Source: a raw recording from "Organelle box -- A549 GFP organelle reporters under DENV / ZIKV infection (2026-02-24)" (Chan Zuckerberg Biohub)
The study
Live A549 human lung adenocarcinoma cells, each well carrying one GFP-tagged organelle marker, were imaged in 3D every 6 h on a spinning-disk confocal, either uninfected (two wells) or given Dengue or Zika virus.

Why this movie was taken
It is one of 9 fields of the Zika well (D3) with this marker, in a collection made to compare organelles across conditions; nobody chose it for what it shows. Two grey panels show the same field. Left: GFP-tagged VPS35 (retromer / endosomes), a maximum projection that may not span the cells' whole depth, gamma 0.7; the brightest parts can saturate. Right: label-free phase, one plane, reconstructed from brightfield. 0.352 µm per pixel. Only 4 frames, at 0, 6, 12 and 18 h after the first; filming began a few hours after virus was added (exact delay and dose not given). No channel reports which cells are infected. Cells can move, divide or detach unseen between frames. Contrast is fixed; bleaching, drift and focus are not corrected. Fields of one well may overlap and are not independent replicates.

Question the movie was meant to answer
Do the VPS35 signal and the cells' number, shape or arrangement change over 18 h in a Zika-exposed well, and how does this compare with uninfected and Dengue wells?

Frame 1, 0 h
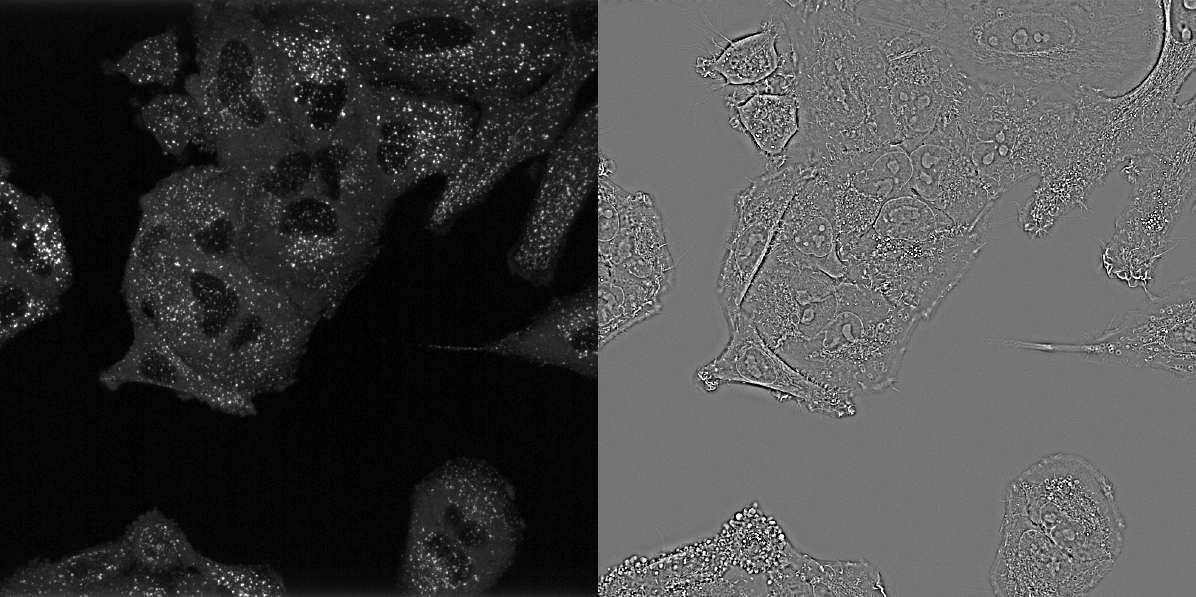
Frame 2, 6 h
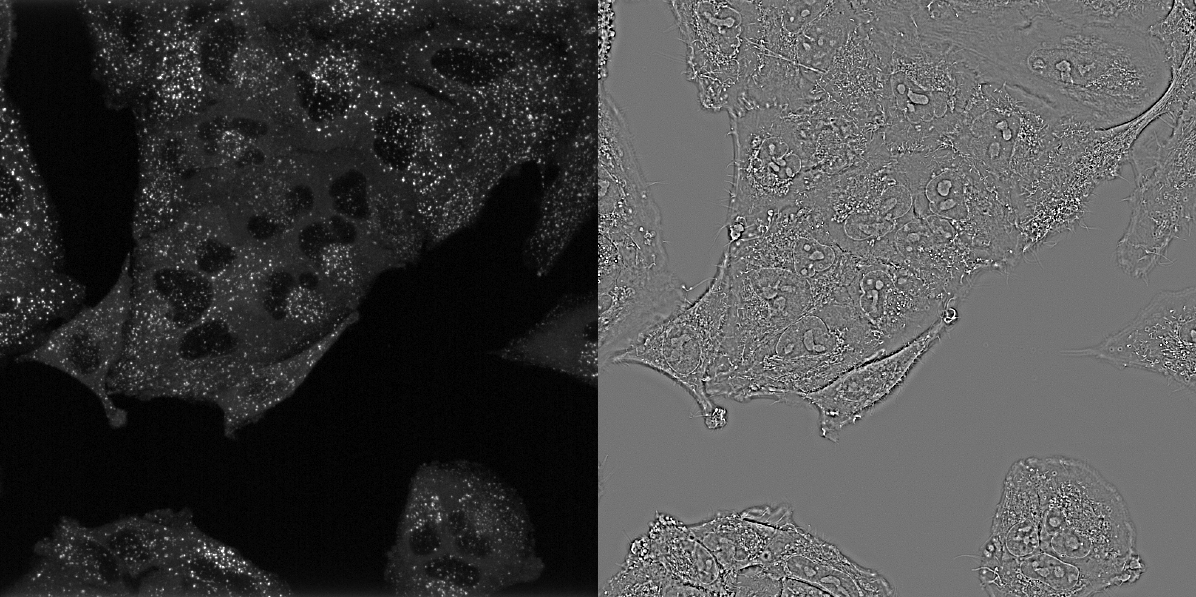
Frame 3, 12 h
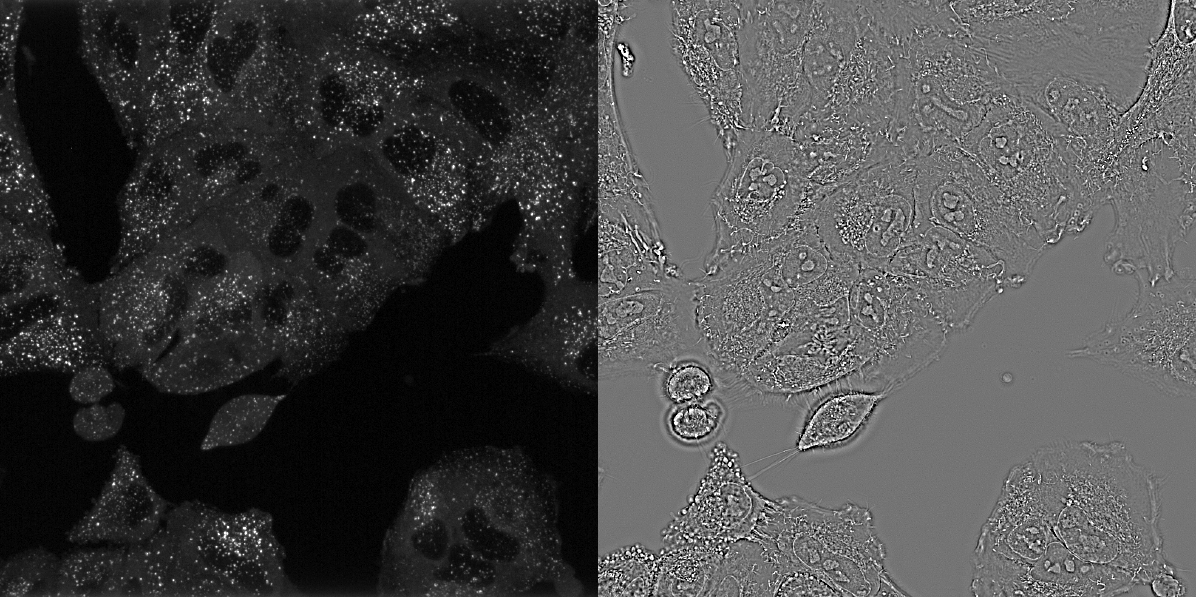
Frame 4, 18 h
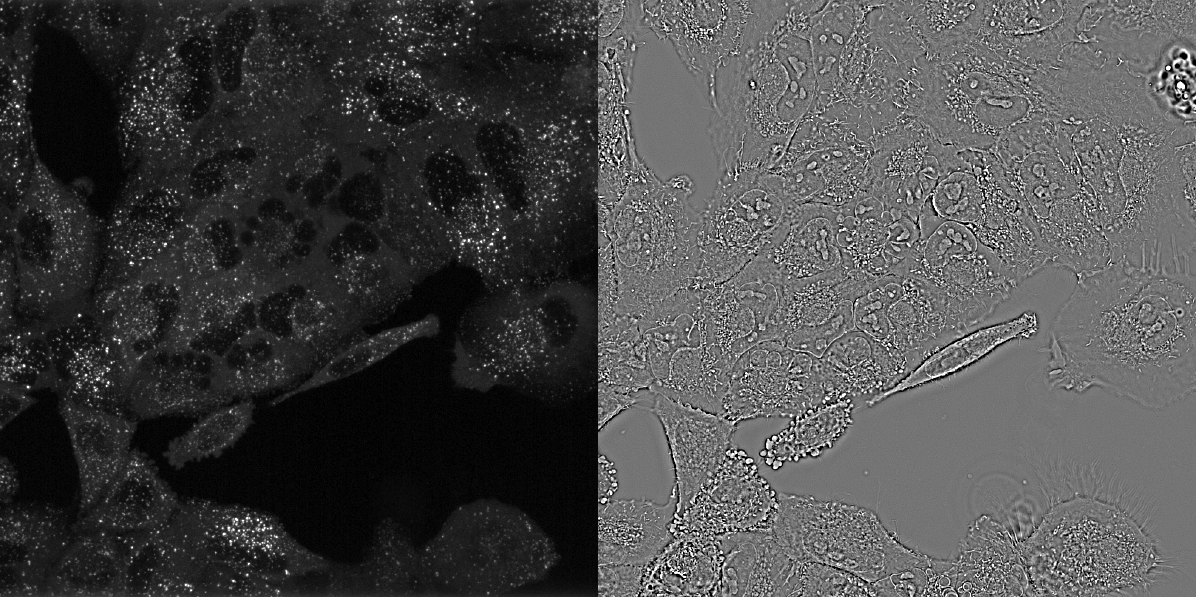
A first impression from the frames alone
Nuclei wrap around a compact nest of fine retromer puncta. Frames: at 6 h an indented nucleus and a separate-looking lobe border a round patch of densely packed puncta. At 18 h lobes nearly ring a similar patch nearby, though identity between them is unproven. Established: centrosomes and late endosomes often lie in a nuclear hollow, and Zika can rearrange cytoskeleton and ER beside the nucleus and indent it. Inference: a contracting perinuclear cage or replication zone could gather endosomes and deform the nucleus before it looks fragmented, or an ordinary centrosomal hub could occupy a ring-shaped nucleus left by faulty mitosis.

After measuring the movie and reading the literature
Dented nuclei around endosome clusters are ordinary
Nuclei curving around a cluster of endosome dots were as common in uninfected cells (27 of 113) as in Zika-exposed ones (18 of 72), while nuclei that look split into three or more lobes were commoner in the one Zika well (22 of 72) than in controls (2 of 113), which is not yet proven to be real splitting or caused by virus.

What cannot be tested here comes first: there is no DNA, centrosome, ER or viral label, no z-stack, and one well per virus. Causes are therefore inferred.

The observation is real. At 6 h two notched nuclei in the lower-central cluster each border a round patch of VPS35 dots; at 18 h nuclei in similar positions still do, and about seven dark lobes nearly ring a grainy zone nearby. Phase confirms the outline and notch of the two notched nuclei. At 6 h the nests hold about twice the spot density of surrounding cytosol.

This is not a Zika feature. Uninfected fields contain clear examples. In shuffled 18 h tiles, indented nuclei with a nest were 18/72 in Zika, 12/48 in dengue and 27/113 in uninfected fields. That meets one of the finder's refutation criteria. The simplest reading is the normal juxtanuclear endosome hub; its centrosome is inferred.

What differs is apparent further lobing. Nuclei with three or more dark lobes were 22/72 in two Zika fields and 13/48 in one dengue field, against 2/113 in three uninfected fields. At 0 h, in half the tiles, they were 1/20, 3/16 and 1/39. The Zika count rises; the dengue count does not clearly do so. Scoring was semi-blind and nuclei are not independent. Automatic segmentation showed no clear separation, but it failed on obvious nuclei and settles nothing.

Projection could have made part of this excess. Cytoplasm above a nucleus can split its dark shadow, and in at least two places phase shows one larger outline where GFP shows several lobes. Other lobes have their own phase outlines. I did not make a phase-confirmed count.

The proposed mechanism is half supported, by literature rather than by this movie. Zika builds a centrosome-organised toroidal viroplasm beside a bean-shaped nucleus, and dengue a similar compartment (PMC8699624). In A549, Zika replication vesicles cluster at the microtubule-organising centre inside cytoskeletal cages (PMC13288479). Granular hollows poor in VPS35 would fit. Gathering of endosomes does not: contrast in the two followed nests fell from 0.098 and 0.137 at 6 h to 0.036 and 0.067 at 12 h, and was 0.047 and 0.079 at 18 h. The rosette interior is no brighter than its surroundings. Focus, bleaching or z-range may contribute.

Faulty mitosis leaving micronuclei remains a main rival, since divisions can hide in 6 h gaps; Zika mitotic defects are in print (abstracts only).

The record reports no result. Overall: an ordinary hub in an indented nucleus, plus an unreplicated excess of apparent lobing in the virus wells that z-stacks with a DNA or lamin label, in several wells, would confirm or remove.

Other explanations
Projection (about 20-25% as the main source of the lobe excess): bright cytoplasm over a nucleus can break one dark nucleus into several. Seen: near (250,345) in the main movie at 18 h and near (265,165) in Zika field 6, phase shows one larger rounded outline where GFP shows two or three lobes. Against for others: separate small phase outlines at (160-210,360) and around the rosette.
Faulty mitosis or micronuclei (about 25%): separate-looking fragments and published Zika centriole defects; divisions could hide in 6 h gaps; none was witnessed.
Well, density or clone variation (about 25% that the excess is not virus-related): one well per virus; three control fields are all low.
Touching nuclei of neighbours or binucleate cells: can mimic lobes; not separable without membrane or DNA labels.
Early apoptosis (about 5%): cells stay flat, spread and GFP-positive.
Rival ranges overlap and are judgements, not measurements.

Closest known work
Nearest: PMC8699624 (opened in passages): Zika forms a toroidal viroplasm organised by the centrosome, in 79% of infected SNB19 cells at 24 h, with the nucleus typically distorted to a bean shape; DENV-2 forms a similar viroplasm. Same: juxtanuclear compartment and indented nucleus. Differs: fixed cells, ER/viral markers, no VPS35; passages read do not mention rosettes.
PMC13288479 (opened in passages): Zika replication vesicles cluster at the MTOC in about 80% of infected A549 cells at 24 h, in vimentin and microtubule cages. Same cell line; passages read do not treat nuclear lobing or VPS35.
PMC10766649 (opened in passages): SUN2 links nucleus and cytoskeleton in flavivirus replication; no nuclear lobing in passages read.
PMC13517270 (opened in passages): NS3 builds a compartment-like structure; passages returned do not address nuclear shape.
PMC7381349 (opened in passages): PML bodies, mitochondria, lipid droplets; not retromer.
PMC5303270, PMC5180086, PMC4350100 (not opened, abstracts only): Zika centriolar foci and mitotic defects; nuclear lobulation from microtubules at nuclear reassembly.
Left as possibly new: apparent rosette lobing filmed live in A549, and no rise of VPS35 in the hollow.

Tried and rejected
First segmentation returned nothing. A faster one missed clear nuclei and outlined gaps; it gave no clear difference between conditions and is not used as evidence either way. Shuffled-tile scoring replaced it: one scorer, GFP only, several fields already seen; the second tile set was scored after the first key was known. Tile borders cut some cells, including the rosette. A phase-confirmed lobe count was not done. Nest discs and control nests were hand-picked. Identity of the two followed cells across 6 h gaps rests on position only. Endosome gathering over time was tested and not supported.

